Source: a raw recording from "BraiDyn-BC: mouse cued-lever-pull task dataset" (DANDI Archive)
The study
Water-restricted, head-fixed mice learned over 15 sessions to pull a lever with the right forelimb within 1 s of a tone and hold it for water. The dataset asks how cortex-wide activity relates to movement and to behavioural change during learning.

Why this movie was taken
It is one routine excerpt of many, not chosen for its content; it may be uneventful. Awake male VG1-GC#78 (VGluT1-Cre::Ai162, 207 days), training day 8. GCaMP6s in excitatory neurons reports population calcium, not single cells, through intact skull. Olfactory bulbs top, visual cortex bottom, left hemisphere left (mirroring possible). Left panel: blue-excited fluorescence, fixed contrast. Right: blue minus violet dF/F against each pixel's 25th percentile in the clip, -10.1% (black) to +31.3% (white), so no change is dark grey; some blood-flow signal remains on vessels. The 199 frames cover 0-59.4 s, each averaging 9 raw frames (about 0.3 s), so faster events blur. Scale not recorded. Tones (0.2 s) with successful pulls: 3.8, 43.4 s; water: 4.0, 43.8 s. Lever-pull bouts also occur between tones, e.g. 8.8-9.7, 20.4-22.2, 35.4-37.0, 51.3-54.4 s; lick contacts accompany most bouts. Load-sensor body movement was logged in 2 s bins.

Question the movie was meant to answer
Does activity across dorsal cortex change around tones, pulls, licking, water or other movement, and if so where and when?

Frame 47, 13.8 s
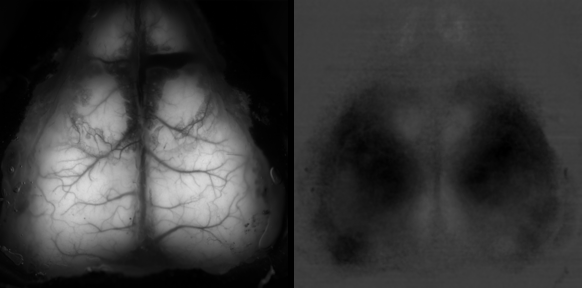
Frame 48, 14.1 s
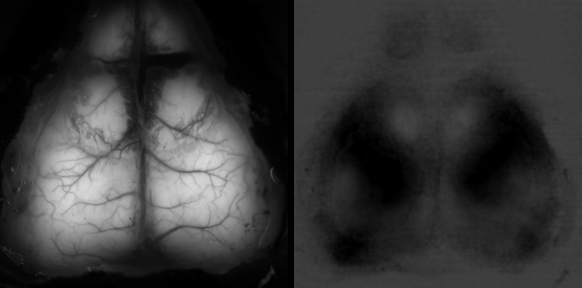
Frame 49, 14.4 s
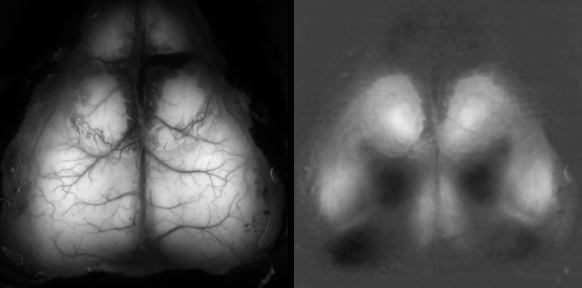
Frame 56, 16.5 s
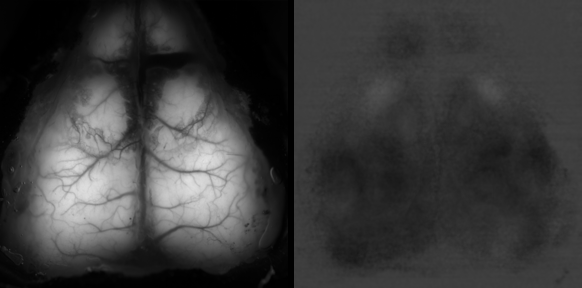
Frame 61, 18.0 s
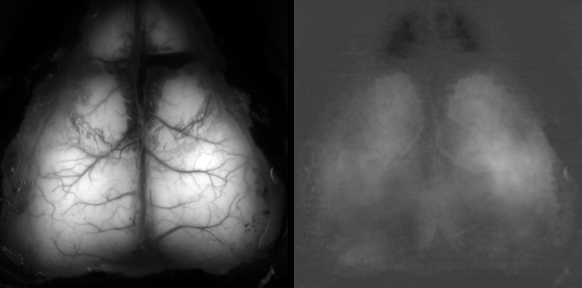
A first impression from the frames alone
One-step bilateral frontal, lateral and retrosplenial burst out of a deep low at pull onset, repeated at 30.9 s. Seen: at 14.4 s medial frontal and lateral cortex jump from below or near baseline to strongly active within one 0.3 s frame, while medial somatosensory patches and visual cortex stay suppressed; the pattern is fading by 15.0 s. The frontal-lateral pattern recurs at 30.9 s (frame 104), also at pull onset, yet most pulls lack anything so strong. Known: medial frontal cortex includes whisker motor cortex, which is strongly linked to barrel cortex, and some GCaMP6 mouse lines show brief abnormal discharges. Inference: this may be a discrete whisking or orienting event, or a hypersynchronous event after a silent period. The background explains neither the selectivity nor the rarity.

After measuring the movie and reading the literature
Recurring brief frontal–lateral cortical flashes in one mouse
Within about a third of a second, a frontal and a side area light up together in both brain halves; 17 such events were counted in three one-minute clips of one mouse, 7 of them outside any lever pull, and their cause is untested.

What could not be tested comes first: no whisker or face video, no 30 Hz traces and no electrophysiology were available, so the cause of this event is open.

What is seen is solid. At 14.4 s two areas on each side, one medial frontal and one lateral, go from slightly below baseline to 16-26% above it within one 0.3 s frame, with a smaller retrosplenial rise, while medial somatosensory and visual cortex stay low. A weaker copy follows at 30.9 s. Raw blue images show both, with almost no implied violet step in frontal and lateral areas and no image shift. Subtraction and baseline choice cannot have made it; averaging over 0.3 s can have made it look more sudden than it was.

In one-minute clips of the same mouse, the event occurs 2, 7 and 8 times on days 8, 7 and 6, and 13 of those 17 pass a second, whole-map detector; one is prolonged rather than brief. Seven are at pull onset, twice chance (p=0.035, uncorrected); three are inside pull bouts and seven outside any. So in this mouse it is neither rare nor simply a pull signal. None of three other mice passed the template, although one resting mouse shows two faint look-alikes. The claim stays with one animal.

The first reader's 'deep low' deserves more weight than I first gave it. In the main clip seven of nine deep troughs led to nothing, but over three days 11 of 26 were followed by an event, six of eight on day 6. Some events began above baseline, so a low is not required. Selection for large rises favours low starts, and chance was not tested.

By position the foci suit whisker motor cortex and barrel field. A small whisk or orienting movement remains likeliest (about 0.5), since mice make whisking bouts of this length (PMC13326863). Against it, none of the seven out-of-bout events had a lick contact and six fell in 2 s bins with below-average body movement. Abnormal discharge (about 0.25) fits the amplitude, symmetry, rate on two days and mouse-specificity (PMC5604087); two-bin rises, graded sizes and the authors' statement speak against it.

The source paper shows lever-aligned responses, but the passages read do not describe this event. Novelty is modest: a recurring two-focus pattern in one mouse. Its face video and raw traces would decide the cause.

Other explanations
1. Aberrant GCaMP-line (interictal-like) discharge, about 0.25. For: >10% dF/F, brief, bilateral, frontal/somatosensory, 0.12-0.13 per s on two of three days (0.03 on day 8), as in PMC5604087; 0 of 3 other mice pass; most out-of-bout events have little logged movement. Against: some two-bin rises, graded step sizes (25.8, 21.1, 18.5 ... 9.8, 9.2, 8.7), two bounded foci, faint look-alikes in another mouse, authors' negative statement (Fig. S2). Not excluded: no LFP, no 30 Hz width.
2. Release or rebound from a cortex-wide low, about 0.1. This is stronger than I first reported. For: 11 of 17 events follow a trough or a pre-event level in about the lowest tenth of frames; on day 6, 6 of 8 deep troughs were followed by one, on day 7 3 of 9, on day 8 2 of 9, so 11 of 26. Against: 15 of 26 troughs gave none, and events at 29.4 and 49.8 s (day 7) and 27.3 s (day 6) began above or well above baseline. Detecting large rises favours low starts; no chance test was run. The low may set the stage rather than cause it.
3. Pull-onset motor command alone, about 0.08: 10 of 17 off onset; 14 of 16 main-movie pulls lack it.
4. Unlogged sound or touch, about 0.05: no task tone at 14.4 or 30.9 s; the lateral focus could be auditory.
5. Motion, blood-flow or display artefact, below 0.02.

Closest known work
Nearest opened: PMC5604087 (Steinmetz 2017, passages): brief, large, bilateral epileptiform events in frontal/motor/somatosensory cortex of some GCaMP6 lines, >0.1 Hz. Same: amplitude, symmetry, rough location, rate on two days. Differs: LFP-backed; Ai162 not in its Table 2 (Slc17a7 with Ai95 0/7); no two-focus pattern in the passages read. What is left as new: only the recurrence of this two-focus pattern in one Ai162 mouse, partly at and partly away from pulls.
PMC13326863 (opened, passages): spontaneous whisking bouts of a few hundred ms with body twitches and pupil dilation; two-photon auditory cortex, no widefield map of the event.
PMC11136495 (opened, passages): twitch/whisk/walk epochs aligned with neurons across dorsal and lateral cortex; cellular.
PMC9671502 (opened, passages): widefield before self-initiated lever pulls; slow pre-movement dynamics.
PMC5938399 (abstract only): barrel cortex projects densely to whisker motor cortex.
PMC10860602 (abstract only): whisking-related inputs to barrel cortex.
PMC6608481 (Vanni and Murphy 2014; not in the open collection, known from its title): spontaneous activity showing reciprocal somatomotor connections; perhaps the nearest widefield precedent, unread.

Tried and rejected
Rejected: motion, blood-flow step, clipping, duplicated frames; exclusive pull-onset locking (10 of 17 off onset); rarity in this mouse. My first version rejected the preceding low using the main clip alone (7 of 9 troughs without a burst); pooled, 11 of 26 troughs had one, so that rejection is withdrawn. Not testable here: raw-rate rise and width, violet images, whisker/face video, LFP, session-wide counts. PMC6086366 and PMC6608481 unavailable. Motif and connectivity searches gave no closer widefield match.

